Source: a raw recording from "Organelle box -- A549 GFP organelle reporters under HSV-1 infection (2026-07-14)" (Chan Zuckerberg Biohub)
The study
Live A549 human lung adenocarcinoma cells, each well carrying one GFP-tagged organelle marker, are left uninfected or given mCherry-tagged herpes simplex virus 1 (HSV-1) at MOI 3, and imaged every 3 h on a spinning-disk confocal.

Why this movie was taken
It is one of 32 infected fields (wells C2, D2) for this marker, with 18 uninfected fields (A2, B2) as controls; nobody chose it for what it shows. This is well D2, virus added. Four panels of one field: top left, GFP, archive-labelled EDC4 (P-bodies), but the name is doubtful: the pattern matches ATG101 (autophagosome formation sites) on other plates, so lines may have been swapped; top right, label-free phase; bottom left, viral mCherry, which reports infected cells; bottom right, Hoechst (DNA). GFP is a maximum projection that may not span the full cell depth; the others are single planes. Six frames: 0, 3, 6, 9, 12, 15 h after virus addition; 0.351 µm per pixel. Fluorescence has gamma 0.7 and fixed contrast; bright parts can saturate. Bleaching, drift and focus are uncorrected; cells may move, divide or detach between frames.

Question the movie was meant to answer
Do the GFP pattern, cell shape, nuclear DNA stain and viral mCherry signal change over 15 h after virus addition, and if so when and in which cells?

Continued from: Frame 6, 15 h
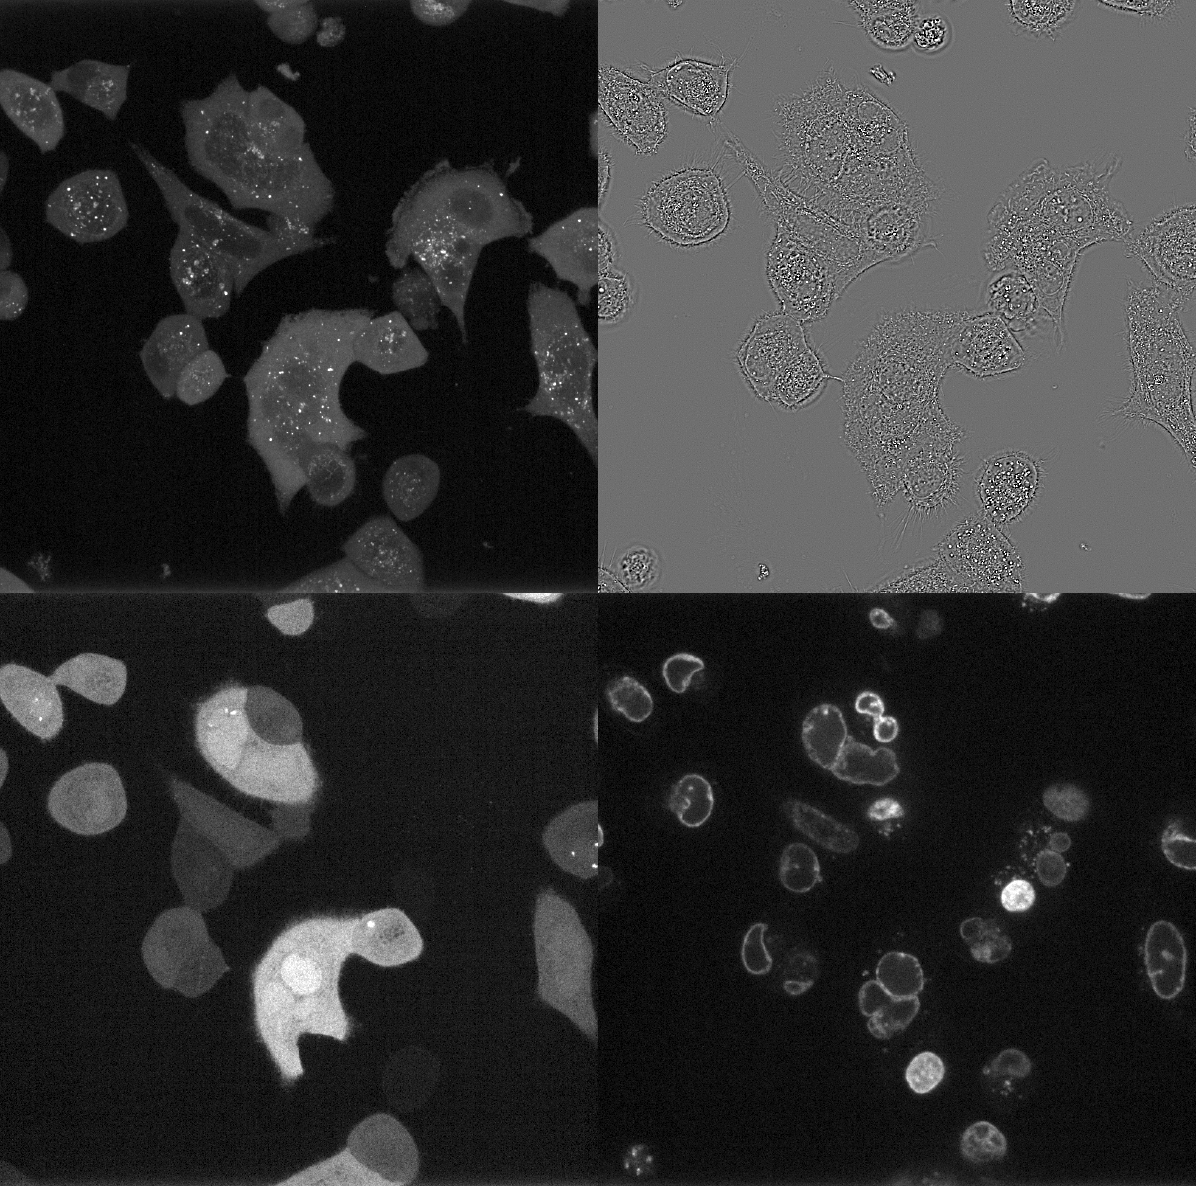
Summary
HSV-1 delivers its DNA into the nucleus, expresses its genes in stages and replicates there. In other work, expanding replication compartments push host chromatin toward the nuclear envelope (PMC6832731). In this field, A549 cells were spread and mCherry-negative at 0 h. Many contracted within 3-6 h, cutting cell coverage from about 45% to 27%, while uninfected fields stayed covered or filled in. The cells most clearly rounded at 3 h all turned positive later, some only faintly and some after re-spreading, but other cells became positive while flat. Viral mCherry became visible at 6 h in a few cells, spread at 9 h and strengthened through 12–15 h, with some cells turning positive only late and nuclei brighter than cytoplasm in the strongest. Many positive cells changed from filled nuclei to reshaped, sometimes larger ones with a thin Hoechst rim, consistent with expanding replication compartments, though viral DNA was not labelled. Two cells of the upper group apparently fused between 3 and 6 h, and two central cells between 6 and 9 h. GFP puncta persisted in infected cells. Most cells remained attached at 15 h, while a right-hand group and a lower small cell stayed largely negative with filled nuclei.

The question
Mostly answered. mCherry clearly changes: absent at 0–3 h, first visible at 6 h, then stronger and more widespread through 15 h. Hoechst also changes clearly, with rims from 6 h and most plainly at 9–15 h, mainly in positive cells; across two infected fields about half the nuclei measured at 15 h had dark interiors, against about 6% in three uninfected fields, and negative cells here keep filled nuclei. Cell shape changes before the reporter: contraction by 3–6 h also occurs in a second field of this well and not in the uninfected fields, so it is probably an effect of virus exposure, although it is reversible in single cells and not required for expression. The apparent fusions are a further likely viral effect. GFP shows no clear viral change: diffuse signal dims and puncta become fewer per area by similar amounts in uninfected fields, so bleaching probably contributes. Curved strands appear in a few cells, most clearly at 12 h, but also in one mCherry-negative cell. The marker's true identity is still needed.

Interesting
1. The apparently fused central cell handles its nuclei unequally. The upper cell's nucleus becomes rimmed and mCherry-rich by 15 h, while the lobed nucleus, already lobed in the lower cell at 0 h, is less enriched. Nuclei sharing cytoplasm may keep separate infection states. Moderately sure; test with membrane dye, z-stacks and labelled viral genomes.

2. Chromatin rims and reporter level are not tightly coupled. A top-edge nucleus is strongly rimmed at 9 h with only faint mCherry, whereas the bottom cell is clearly positive at 15 h with a still-textured nucleus. Viral dose or cell-cycle stage might set the order. Moderately sure, given single planes; test with ICP4 or ICP8 imaging at shorter intervals.

3. Negative cells cluster on the right, apart from a trace in one compact cell there, and the lower small cell stays negative while touching a strongly infected one. They may have escaped entry, silenced viral genomes or be delayed. Sure of low reporter, unsure of cause; test with genome FISH, ICP0 staining and longer imaging.

